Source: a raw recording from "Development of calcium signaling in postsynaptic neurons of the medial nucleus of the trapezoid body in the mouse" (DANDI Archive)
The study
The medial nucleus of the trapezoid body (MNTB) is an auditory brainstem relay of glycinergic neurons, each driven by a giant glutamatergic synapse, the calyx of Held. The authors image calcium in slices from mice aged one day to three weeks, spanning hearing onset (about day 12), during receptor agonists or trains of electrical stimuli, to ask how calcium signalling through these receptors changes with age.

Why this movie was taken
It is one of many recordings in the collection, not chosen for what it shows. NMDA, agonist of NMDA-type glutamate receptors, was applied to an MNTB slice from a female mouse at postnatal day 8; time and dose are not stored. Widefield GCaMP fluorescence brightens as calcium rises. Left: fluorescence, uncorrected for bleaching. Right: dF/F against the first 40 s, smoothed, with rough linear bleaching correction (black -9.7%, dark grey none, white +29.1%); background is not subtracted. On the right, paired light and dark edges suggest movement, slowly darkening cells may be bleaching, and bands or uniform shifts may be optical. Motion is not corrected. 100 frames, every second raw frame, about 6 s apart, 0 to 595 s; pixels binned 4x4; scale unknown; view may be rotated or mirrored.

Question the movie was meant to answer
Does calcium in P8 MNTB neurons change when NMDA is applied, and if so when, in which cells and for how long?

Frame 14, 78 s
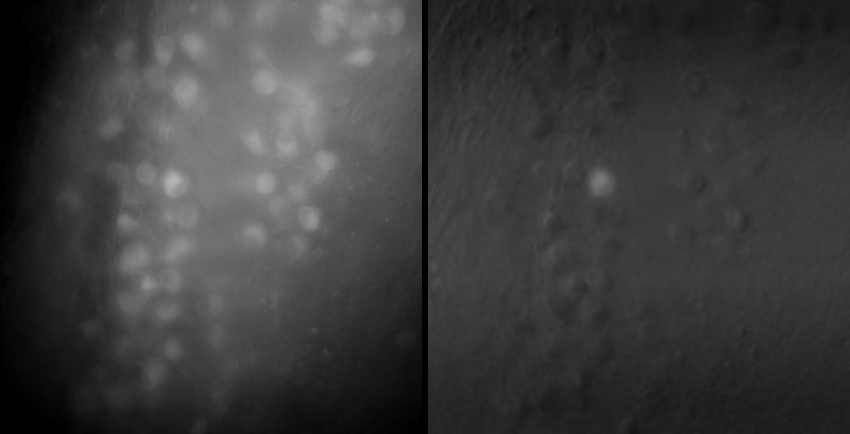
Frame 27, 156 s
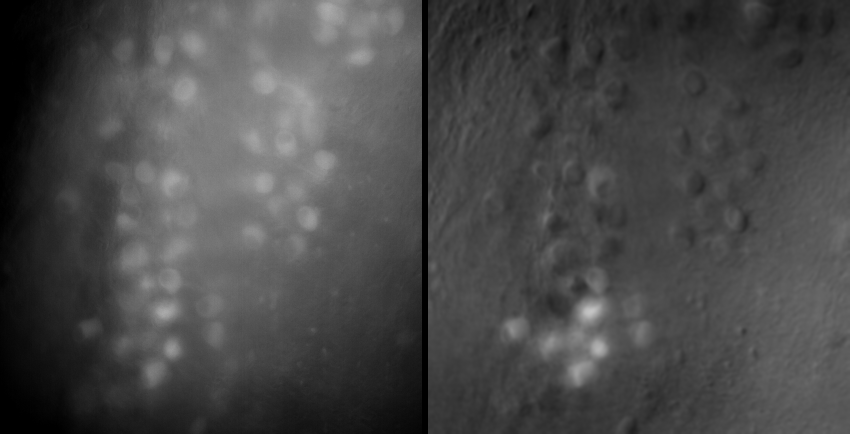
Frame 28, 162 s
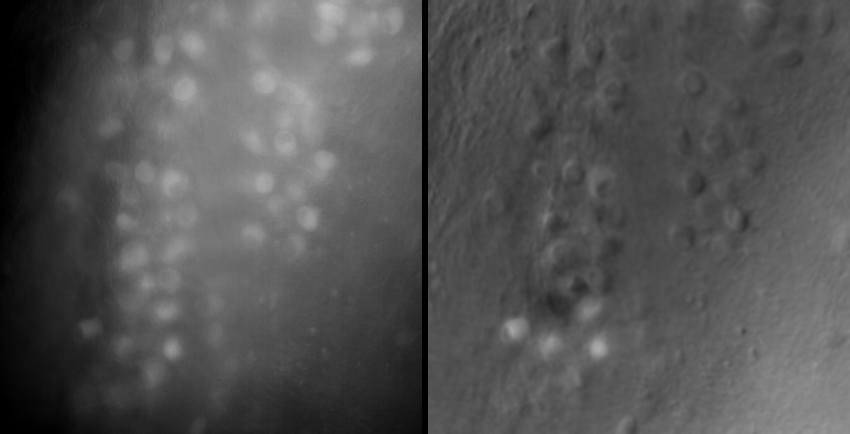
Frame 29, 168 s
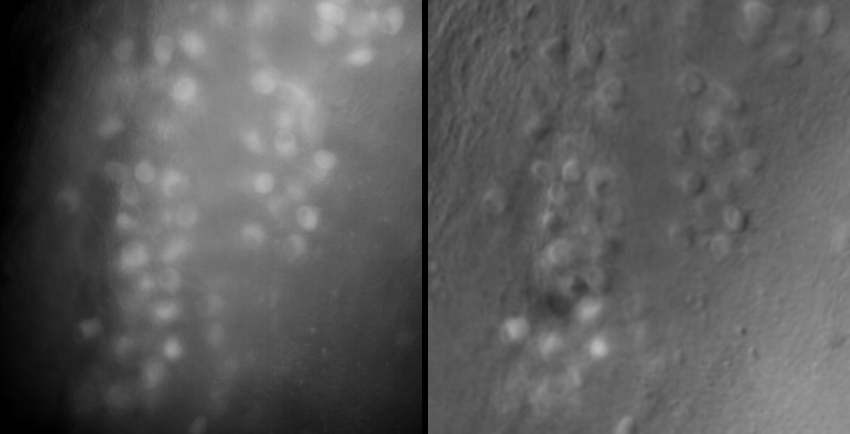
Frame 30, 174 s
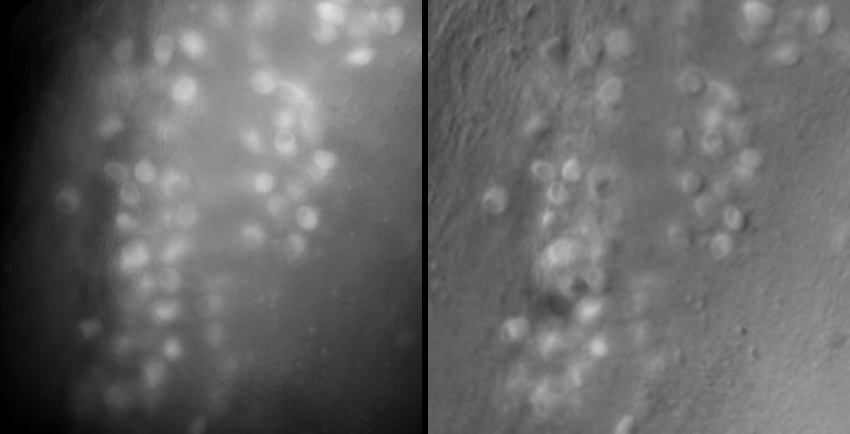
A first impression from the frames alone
The neuron that slowly loaded calcium before the drug appears to miss the collective response and end dark. Seen: this soma brightens alone and slowly, peaks near 78-90 s, then develops a dark notch by 114-150 s. At nearly the same position there is a dark centre with at most a pale halo at 174-222 s, when neighbours are near peak, and a dark spot remains at 595 s. The notes follow its decline but do not link it to the dark cell. Inference: its early load may have left it unable to respond (inactivated channels, depolarised or injured cell), or it lost indicator by leaking or rupturing. The rival is simple: the soma drifted or went out of focus, so the dF/F compares its place with tissue that replaced it.

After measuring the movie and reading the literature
A neuron active early skips the group response
In a brainstem slice from a baby mouse, one nerve cell slowly brightened and faded by itself, and about two minutes after that rise began, when 41 of 48 measured cells gained brightness over their surroundings, it did not (lowest of the 48); why is not known, and most other cells that failed to gain had shown no clear early rise.

The tests that would establish a cause come first, because they are missing or negative. Drug timing is not stored, no death marker exists, and across four movies early excursion did not predict response (all p>0.2). What follows concerns one cell.

That cell, near y=182, x=173, nearly doubled its contrast over the local background by 78 s and then decayed. When the field brightened at 168-198 s its raw brightness rose too, but the ring around it rose more, so most of its apparent increase is out-of-focus light. Relative to its surround it had the lowest change of 48 tracked somata, 41 of which gained; its ratio was 0.77 against a median of 1.77. A template fit allowing movement and blur reaches at most 1.08, against about 1.5-2.1 for eight hand-picked somata, and the same fit recovers the cell's own early rise as 1.62. Motion was only 1-3 pixels, blur did not grow, and difference images show a soma-shaped hole where the early disc had been. The first reader's refuting case, a displaced soma that rises with the population, was looked for and not found.

Some measurements point the other way. The template amplitude creeps from 0.94 to 1.08, one edge gains about 170 units, and the shape match drops to 0.80, so a small or overlapping response is possible. The notch is a dimmer part of the soma rather than an early loss below baseline. Ending dark is ordinary: 29 of 48 somata do, after drift and defocus.

The proposed cause is untested. Of three somata here with lone early events, one did gain. Five of the other six non-gainers lacked a clear early event, and 18/49, 16/45 and 9/42 somata in three other NMDA movies did not gain. One defocused cell in rec_16244090 is suggestive at best. A compromised or refractory neuron is my leading account at about 45%, with coincidence at about 33%. Rupture before the response is unlikely.

The source paper averages 8-12 in-focus cells per slice and mentions neither kind of outlier in the passages read and searched. The nearest paper opened, PMC9313431, lists spontaneous pre-agonist calcium dysregulation and indicator loss as reasons to exclude cultured neurons. What remains new is a single example in this tissue, and a caution: without local background subtraction this cell would be scored as a responder.

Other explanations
1. Coincidence, about 33%: somata with no contrast gain are common (8/52 here, more elsewhere) and early excursion does not predict response. Against: it is the lowest of 48.
2. Early responder: the rise at 54 s was its own drug response at wash-in, then desensitisation, about 8%. Drug timing is not stored, so not excluded; no neighbour joins it for about a minute, and most wait over 100 s.
3. Drift, defocus or cell replacement, about 8%. For: target shape correlation falls to 0.80. Against: 1-3 px motion, blur 1 px or less, and the hole matches the disc. This probably explains much of the late dark spot.
4. Indicator loss or rupture, about 6%. For: contrast keeps falling. Against: gradual, with no abrupt loss before the response; most somata also end dim.
A small response masked by haze subtraction remains possible (template 0.94 to 1.08). Sensitivity to ring size was not tested; the template fit is the only independent background model.

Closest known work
PMC9313431 (opened), the nearest: cultured rat cortical neurons under glutamate; its exclusion criteria list cells that spontaneously lost calcium control before glutamate (rare, seen only with MG132 by its Appendix, though a table note lists one in vehicle) and cells that lysed and lost indicator. Same: a spontaneous calcium event before agonist, treated as a nuisance. Differs: culture, synthetic dye, lasting deregulation.
PMC4731592 (opened, a check, but only reference-list passages returned; opening of abstract read): raised intracellular calcium inhibits NMDA receptors, studied in CA1 synaptic currents. Same: a possible mechanism. Differs: no soma silent to bath NMDA after a slow event.
PMC13679670 (opened): same preparation, averages.
Other hits seen as titles and openings only.
What is left as new: one example in an MNTB slice of a lone early rise followed by no contrast gain during the collective NMDA response. No new mechanism.

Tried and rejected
Drift, focus and cell substitution as the cause of the missing gain: tested by patch tracking, blur-matched template fitting and motion-corrected difference images; judged unlikely in the critical window, accepted as a contributor to the late dark spot.
Excerpting and averaging: there is no projection. Every second raw frame is kept (6 s), so a brief response could be missed, but the collective response lasts many frames. 4x4 binning does not blur a 30 px soma away. Widefield haze does matter: it makes this cell seem to rise in dF/F, and haze subtraction could hide a small gain.
Saturation: 0.3% or less of pixels here, but it invalidates one candidate in rec_16244090. Indicator ceiling: unlikely. Abrupt rupture before the response: not seen.
A rule that early risers respond less: not supported, low power. The excursion score there is relative to the pre-drug median, so it can underrate long slow rises.
A first rec_16244090 check failed on an array-size error and was rerun.

